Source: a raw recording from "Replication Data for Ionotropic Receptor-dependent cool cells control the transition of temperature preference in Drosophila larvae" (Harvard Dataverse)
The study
The authors examine temperature sensing at early and late larval stages of Drosophila, focusing on dorsal organ cool cells (DOCCs), three sensory neurons per side, each with a dendrite bulb.

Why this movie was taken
It is one of 21 calcium recordings made to compare DOCCs at 72 and 120 h after egg laying; this larva is 72 h (early third instar). The head of a live Ir21a-Gal4;UAS-GCaMP6m larva is held in PBS between slide and coverslip. Grey is GCaMP6m fluorescence (brighter with more calcium) plus background, probably autofluorescence. Not all labelled cells need be in view. Each frame is a maximum projection of a confocal z-stack; 87 frames, 2.41 s apart, 0 to 207.3 s, 0.298 µm/pixel. Nominal protocol: about 26 °C for 30 s, then cooling towards 14 °C at 30-60, 90-120 and 150-180 s (about frames 14-26, 38-51 and 63-76), each followed by 30 s of rewarming. This recording's actual temperature trace is unknown and may be offset by several seconds. Contrast is fixed within the movie. There is no motion correction, so movement and focus shifts can also change brightness.

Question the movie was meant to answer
Does calcium in the labelled cells change during the temperature cycles, and if so when, in which cells, and how consistently across cycles?

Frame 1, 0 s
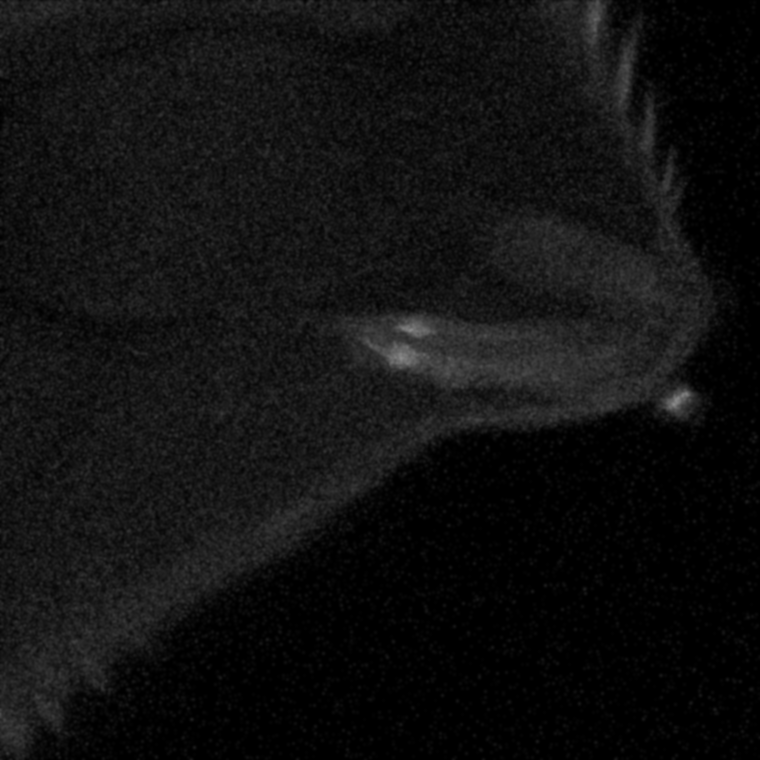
The dorsal organ cool cells are sensory neurons at the larva's head tip, three on each side. Each has its soma in the dorsal organ ganglion, a dendrite running forward to a bulb that stays inside the head, and an axon carrying spikes back to the brain. Other work shows that cooling excites them through the ionotropic receptors Ir21a, Ir25a and Ir93a [PMC11459462]. Depolarization lets calcium in, and warming lowers it, so the cells report temperature change and help the larva avoid cool places [PMC4851551]. Ir21a-Gal4 drives GCaMP6m here, and three cooling and rewarming cycles will test whether calcium follows temperature in this 72 h larva.

Before the first nominal cooling, two compact bodies stand out modestly at the rear of a faint, elongated tissue leading to the head tip. They are probably two cool-cell somata in the ganglion, and the thin process leaving the lower one rearward could be its axon. A third cell may be out of view or too dim. The modest signal fits resting calcium at about 26 °C, though one frame cannot separate that from indicator level. No dendrite can be traced with confidence. The bright spot at the tip is more likely autofluorescent cuticle than cool-cell endings, because in other work it is the warm cells' dendrites, not the cool cells' bulbs, that reach the dome [PMC11459462]; its response to cooling may help decide.

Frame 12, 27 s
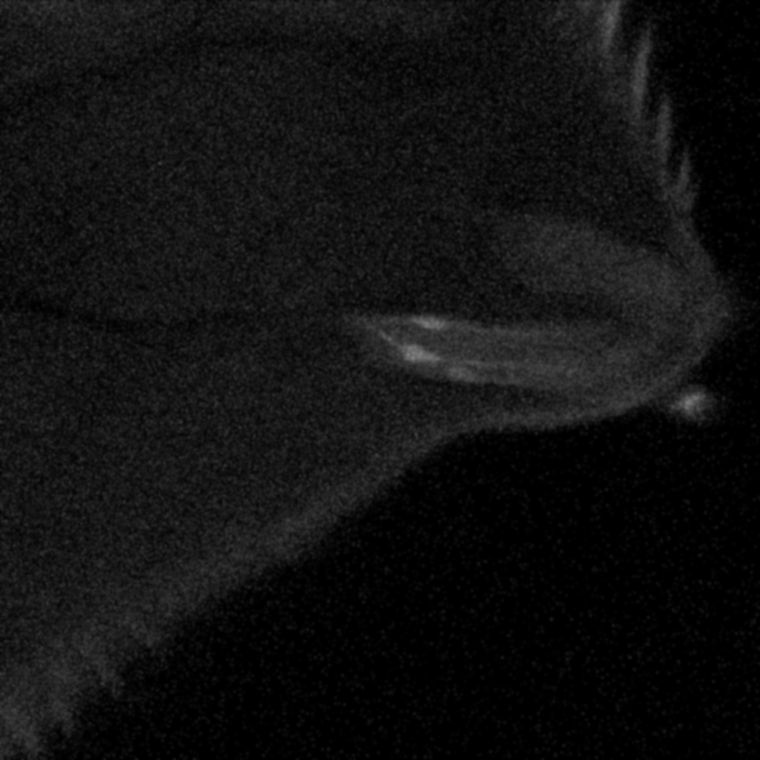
Both probable cool cells stay near their resting calcium level through the warm baseline: neither soma shows a sustained rise before the nominal start of cooling, and the upper one even eases slightly. This fits neurons that are not being strongly driven while temperature holds steady, though the actual temperature is unknown and slight indicator bleaching could add to the easing. The brief blurring of both somata at 19-22 s affects their neighbours too, barely changes the lower cell's total signal and reverses by 27 s, so head movement or a focus shift explains it better than a calcium change.

The cells' shape is now clearer. Each soma appears to send a fine process forward along the organ, probably its dendrite, which fades before the dome. Rearward processes from the two converge, as axons leaving the ganglion together would. A dimmer swelling just ahead of the lower soma could be the third cool cell or part of the lower cell's dendrite. The tip spot moves with the head, so it is attached there, but its identity remains open.

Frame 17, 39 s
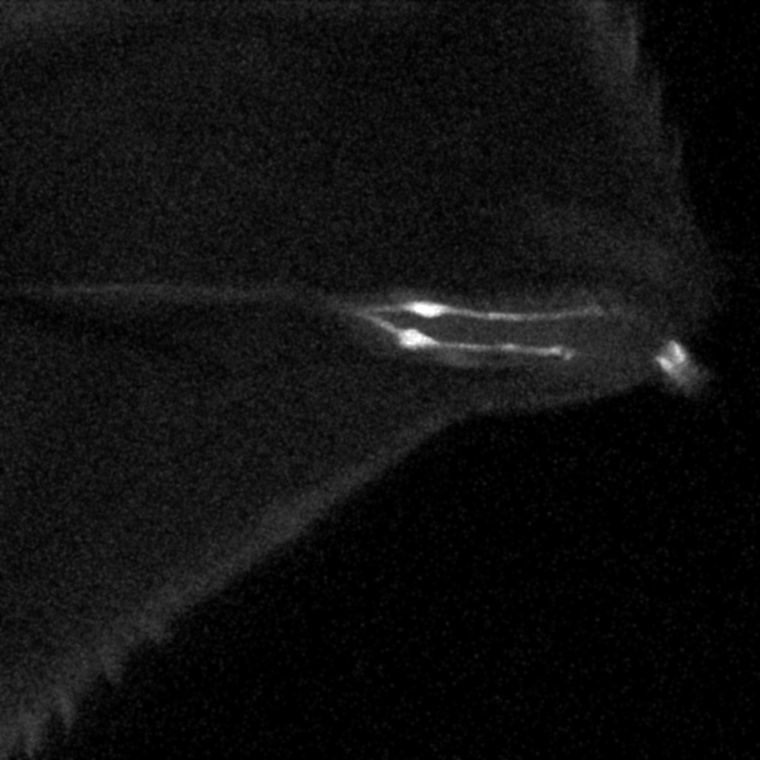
Both cool cells have switched on together, as expected if cooling has begun. Their somata and fine processes start to stand out at 31 s, brighten steeply by 36 s and stay high at 39 s. The surrounding tissue does not brighten, so focus alone is a poor explanation, though it may have sharpened the processes. Cooling probably opens the Ir21a/Ir25a/Ir93a receptors in the sensory endings, and the depolarization spreads to the soma, where voltage-gated channels likely add calcium. At 2.4 s per frame, soma and dendrite rise too closely to order.

Calcium now outlines each dendrite to a small terminal swelling, probably its bulb, short of the tip spot. The axons join and run toward the brain. The dim swelling lies beside the lower dendrite and barely changes, so it is not part of it; it could be a silent third cell or other tissue. The tip spot had already sharpened at 29 s, before the neurons responded, which favours cuticle or another head structure over cool-cell endings.

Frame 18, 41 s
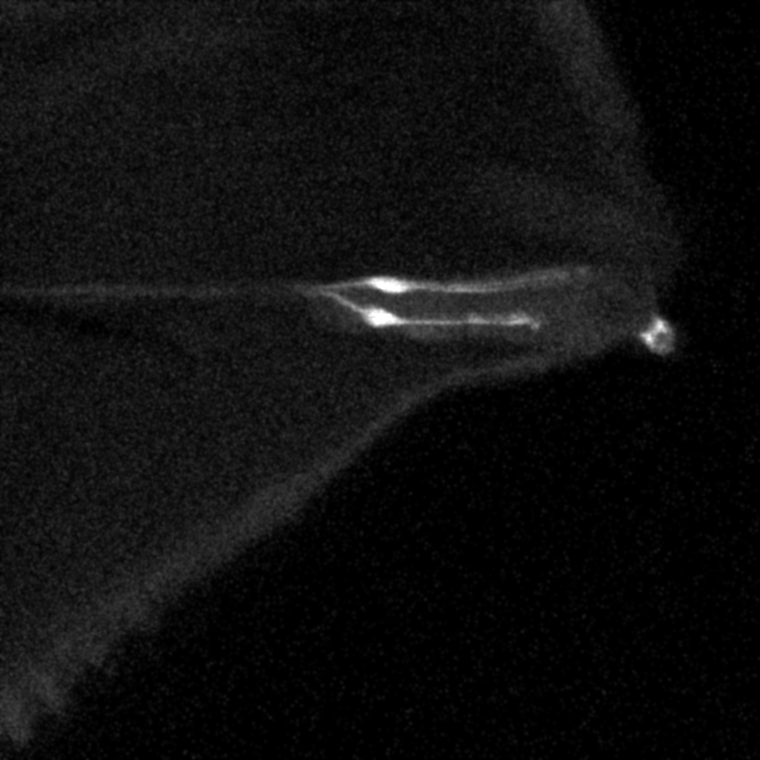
Both cool cells hold their high calcium, so the response that began at 31-36 s is now sustained rather than a brief spike. Their somata are at least as bright as at 39 s, and the lower dendrite stays lit to its probable bulb, as expected if cooling is still driving the receptors. GCaMP6m decays too slowly to show whether firing is steady or already easing.

The head moves in this interval, probably by muscle contraction: both somata shift rearward more than the tip spot does. The upper dendrite broadens and looks doubled and fainter toward its end, best explained by movement while the z-stack was collected, not a loss of calcium there. The swelling beside the lower dendrite remains dim, so there is still no evidence of a third responding cell.

The tip spot now resolves into a ring around a darker centre, separate from both dendrites. This further favours a cuticular structure, perhaps the rim of a sense organ, over cool-cell endings.

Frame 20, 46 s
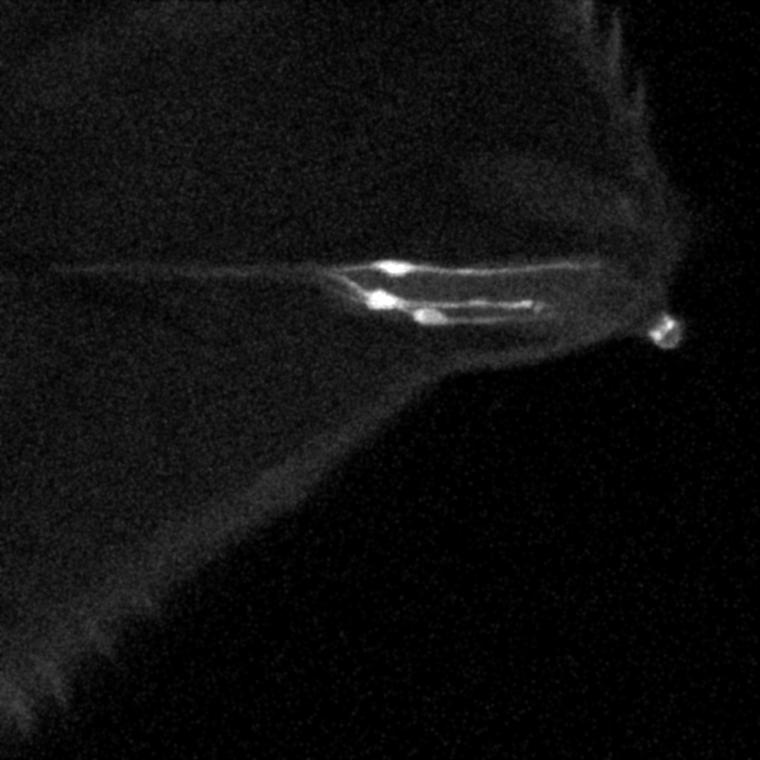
A third cool cell has probably joined the response, several seconds after its two neighbours. The dim swelling beside the lower cell sharpens slightly at 43 s, then becomes a bright soma by 46 s with its own dendrite running forward, parallel to the lower cell's. This settles the earlier doubt: the swelling is a neuron, not other tissue. The head edge also changes at 43 s, so movement may have brought the cell into the imaged depth. However, its steep brightening comes afterwards, while the other two somata hold roughly steady, which favours a real calcium rise about 12 s behind theirs.

Its place and timing identify it as the probable B-type cool cell. In other work each ganglion holds two A-type cells, which respond together, and one B-type cell, which sits farthest forward, tends to have a shorter dendrite and responds more slowly [PMC11459462]. This cell's soma is the most anterior of the three and its faint dendrite, about 40 µm long, is the shortest. B-type somata contain less IR93a than A-type ones [PMC11459462], so fewer working receptors could explain the delay; a less excitable membrane is another possibility, and later cycles can test whether the delay repeats.

The upper dendrite is a single thin line again, supporting movement as the cause of its earlier doubling.

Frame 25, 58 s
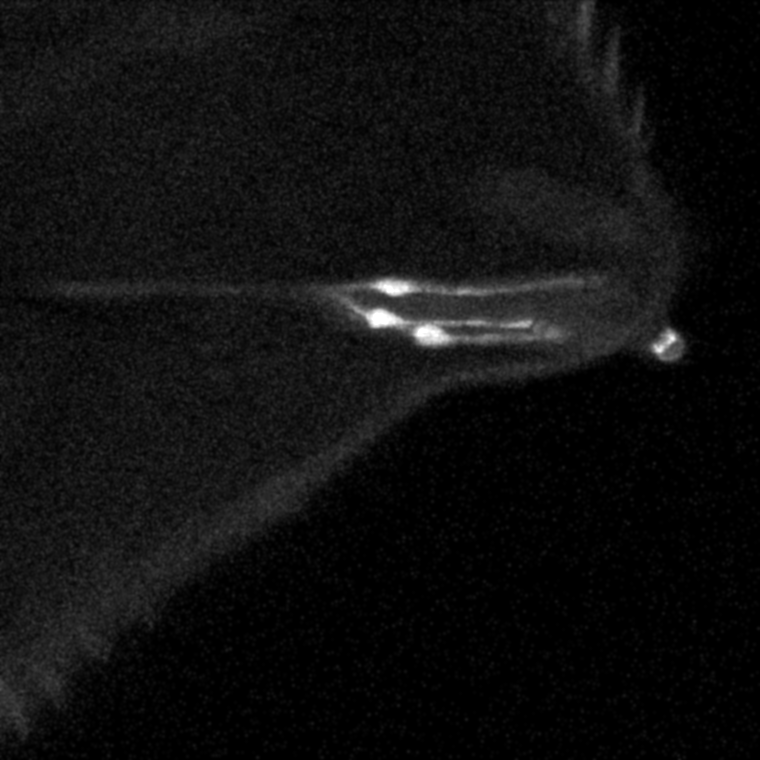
All three probable cool cells now hold high calcium together near the end of the nominal cooling, and none has begun a clear decline. The late cell climbs steeply after 46 s, matches its neighbours by 48-51 s and then holds level through 58 s, its dendrite lit along its length. The other two change little over this time, although their brightest parts saturate, which could hide a further rise or slight easing. The late cell's rise to a plateau strengthens the case for a real response with a later onset, as expected of a B-type cell, through either a colder activation point or slower excitation.

The late cell's dendrite runs to a diffuse swelling just beyond its neighbour's ending, probably its own bulb, so these two cells likely sample nearly the same spot. A local temperature difference is thus a weak explanation for the delay. The brief blurring and doubling of the dendrites at 53 s reverses by 55 s, so it reflects movement. Rewarming should now test whether calcium falls in the same order.

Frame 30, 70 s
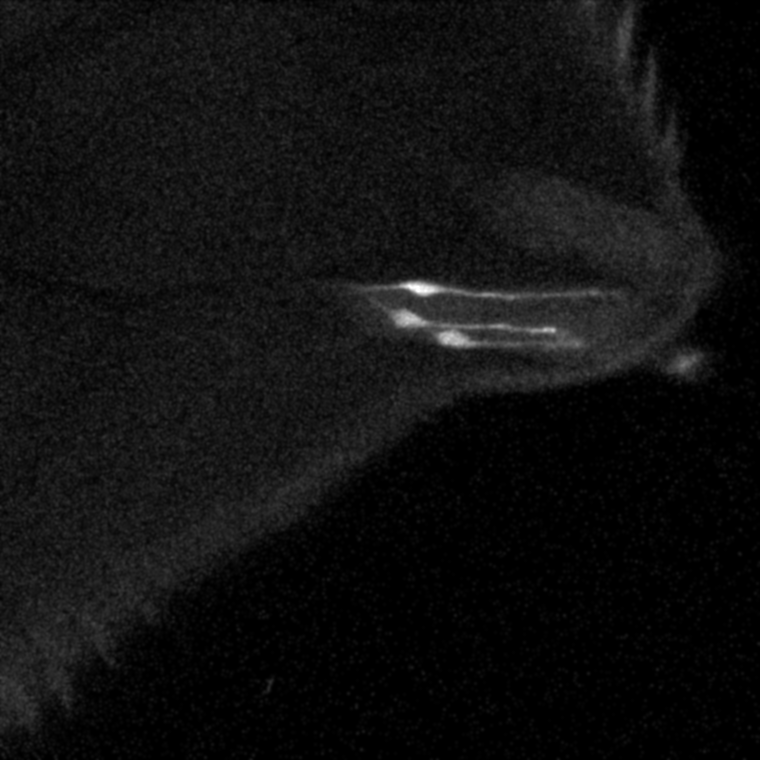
The cool cells hold high calcium for the first several seconds of nominal rewarming, then two of them probably begin to shut off. All three somata stay bright through about 65 s; the two lower ones start to ease at 67 s and are clearly dimmer by 70 s, while the upper cell changes little. Warming should close the cold-activated receptors and let calcium be pumped out, with slow indicator decay and any temperature offset adding to the lag.

The head advances meanwhile, and the tip spot blurs and the axon fades before the somata dim, so a focus shift contributes. Yet all three dendrites remain sharp, which leaves a real somatic fall plausible, though the middle soma also softens at 70 s and may be partly leaving the imaged depth.

The late cell and its early-responding neighbour dim together, so the fall does not simply reverse the order of onset. That gives no support, so far, to a higher threshold in the late cell.

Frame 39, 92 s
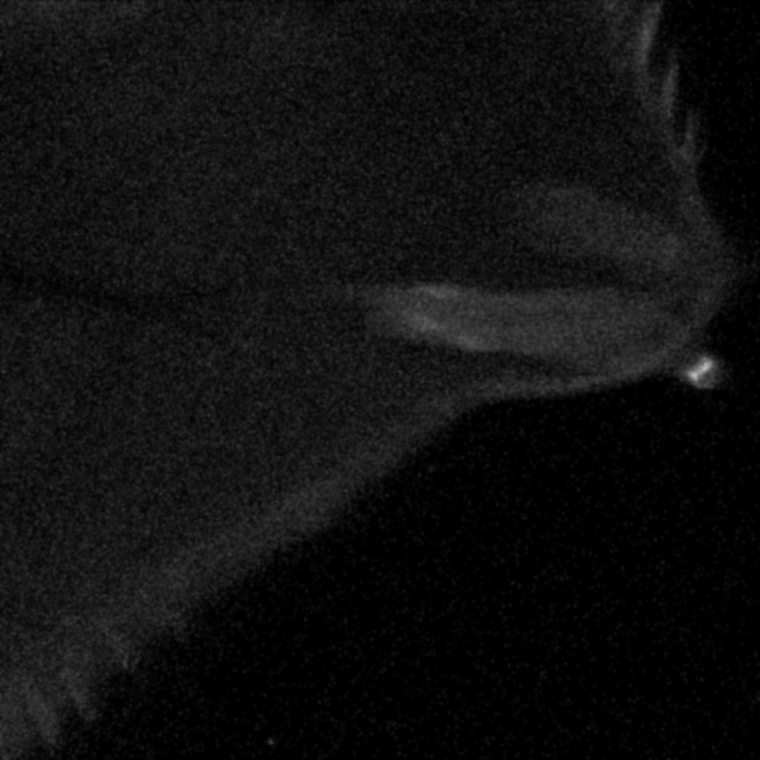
All three cool cells have switched off during rewarming and show no second response yet. The lower two keep fading at 72 s while the upper stays bright. By 77 s all three somata and dendrites have dropped steeply, and by about 82 s only faint somata remain. The surrounding organ stays visible at an unchanged brightness, so the cells have not simply left the imaged depth. This confirms the real calcium fall suspected at 70 s. Warming probably closes the cold-activated receptors and repolarizes the cells, so calcium entry stops and pumps clear the rest.

The upper cell falls last, about 3-4 s behind the others, but near-saturation and the focus shift could have exaggerated the difference. From 82 to 92 s the two early cells drop below where they began, to less than half of their signal before cooling. The tip spot is about as blurred until 87 s as it was before cooling, and a stronger blur at 19-22 s did not dim the lower soma this much, so focus alone is a poor explanation. The cells were probably partly active at the start, and warming has suppressed them below that level, as the known fall in signal on warming would predict [PMC4851551]. The tip spot sharpens from 89 s while the neurons stay dim, which again argues against cool-cell endings.

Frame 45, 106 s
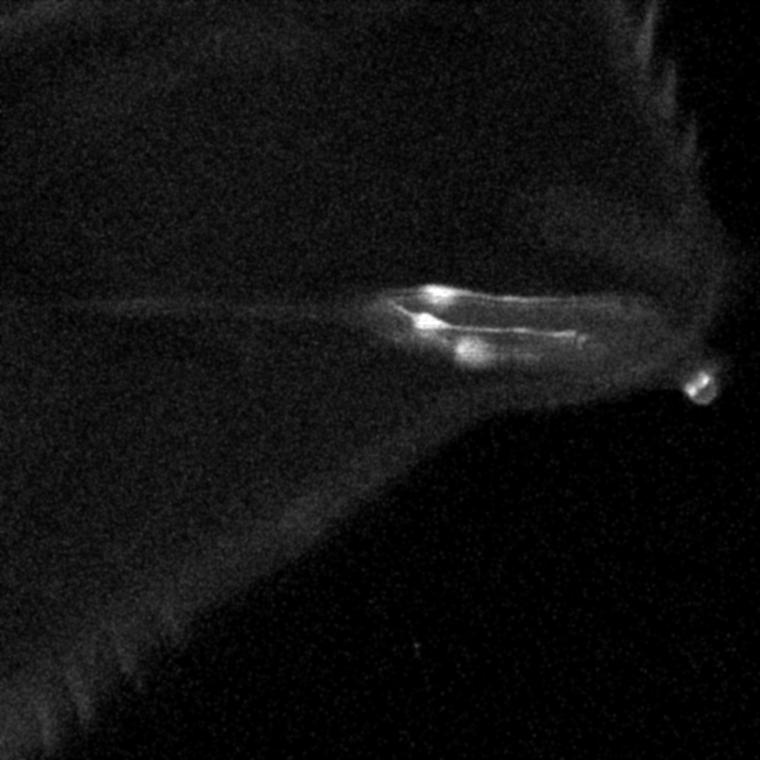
The cool cells have switched on again, so the response follows the second cooling as well as the first. All three stay quiet through 96 s. At 99 s the upper soma lights up with its dendrite and axon, while the middle soma is only starting to brighten; by 101 s both are bright and the middle dendrite is lit to its probable bulb. The surrounding organ brightens far less, so renewed calcium entry explains this better than refocusing alone, although the middle soma also sharpens. The upper cell's apparent one-frame lead is therefore uncertain.

The probable B-type cell lags again: its soma is dim at 101 and 104 s, then bright at 106 s. The repeated order favours a stable difference between cells, such as a colder activation point or slower excitation. The lag has roughly halved, to about 5-7 s, but not because this cell is quicker: it starts about 15 s after the nominal switch in both cycles, while the two early cells start about 9 s after it, against 3-4 s in the first. A simple delay in the stimulus would have moved all three, so the early cells have probably become slower to respond, perhaps because warming left them suppressed. The head shifts at 106 s and the third soma looks blurred, so movement may affect its apparent timing.

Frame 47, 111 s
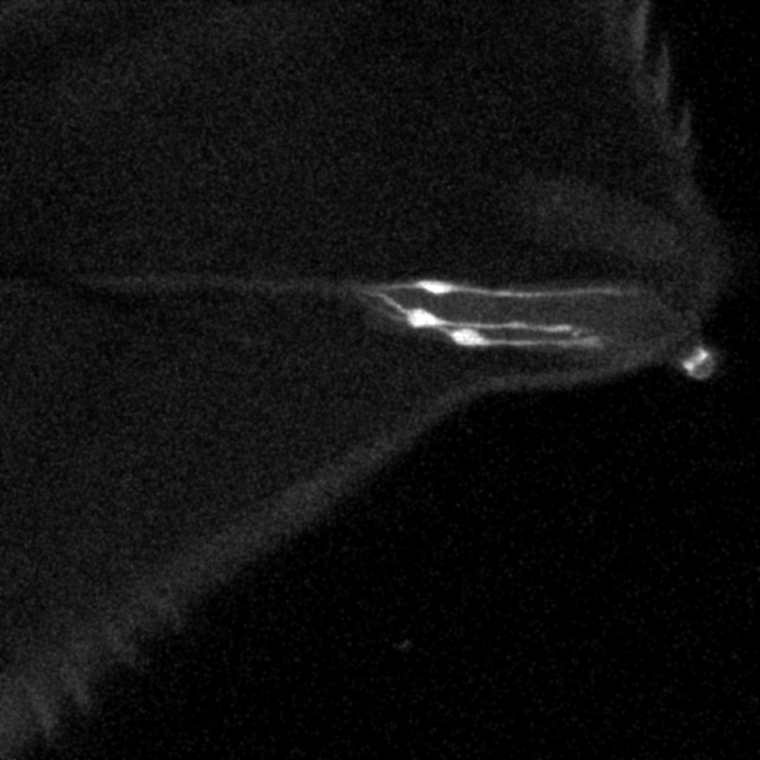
All three cool cells are now strongly active in the second cooling, and the third has caught up with its neighbours. Its soma, already bright but blurred at 106 s, is compact and about as bright as the other two by 108-111 s. Its dendrite, faint at 106 s, is lit to the probable bulb just beyond its neighbour's ending. The surrounding organ looks no brighter, so calcium has probably continued to rise, although better focus certainly adds to the dendrite's appearance.

The head is still moving: the upper and middle somata and dendrites blur at 108 s as the third cell sharpens, then all are crisp at 111 s. The blur is therefore not a dip in calcium, and the size of the third cell's rise after 106 s remains uncertain. Recruitment of the same three cells, with the same one last, shows that the response repeats across cycles. The shared axon tract toward the brain is also clearer, but its sharpening cannot be read as extra firing.

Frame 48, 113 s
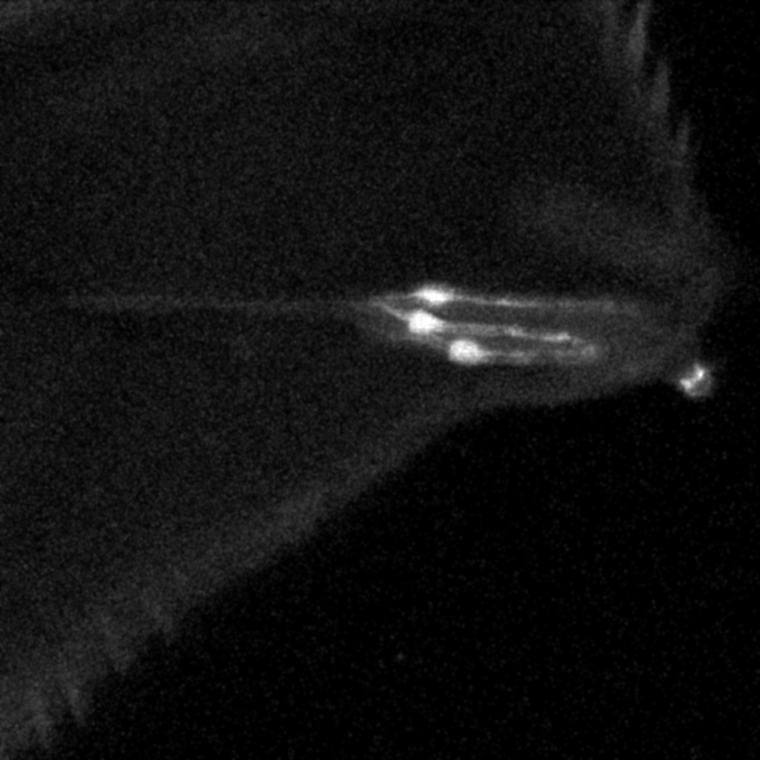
All three cool cells stay strongly active in the second cooling, and calcium shows no clear change over these 2.4 s. Their somata remain about as bright as at 111 s, as expected if cold is still holding the receptors open. Since they are probably near the detector's limit, a small rise or easing could go unseen.

What changes is the position of the head, probably through another muscle contraction. The tip spot and the third cell shift sideways more than the middle soma does, so the tissue bends or tilts rather than simply sliding. The dendrites broaden and partly double, and the somata look rounder, as when tissue moves while the z-stack is collected. The fainter dendrites and axon tract therefore do not show calcium leaving these processes, and the rounder somata do not show cell swelling. The third cell stays bright despite this movement, which supports sustained activity after its late onset.

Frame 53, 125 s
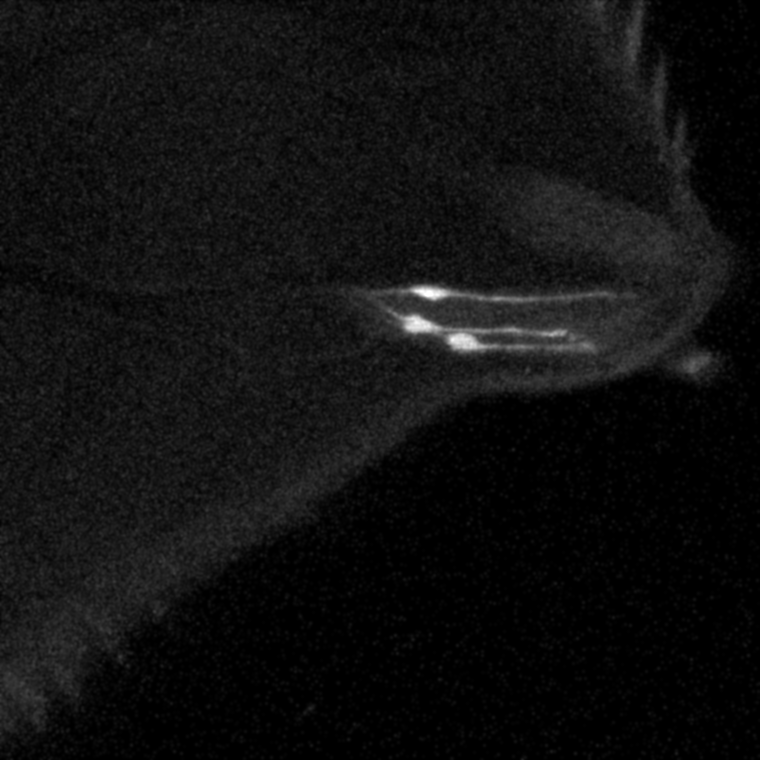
All three cool cells keep their calcium high through the end of the second nominal cooling and about 5 s into rewarming, so their response again outlasts the nominal switch. Slow GCaMP6m decay, delayed warming at the larva or continued firing could each explain the lag. The middle and third somata look slightly greyer at 123-125 s while the upper stays bright. This may be the start of the same unequal shut-off seen in the first cycle, but the difference is too small to call yet.

The head also changes depth or tilt. The tip spot and the axon tract fade from 121 s, while all three dendrites stay lit, so the axon's dimming does not show that signalling to the brain has stopped. A similar fading preceded the first calcium fall, so movement may recur with the temperature cycle and must be separated from any decline. With the dendrites crisp again, the upper one clearly reaches farther toward the dome than its neighbours.

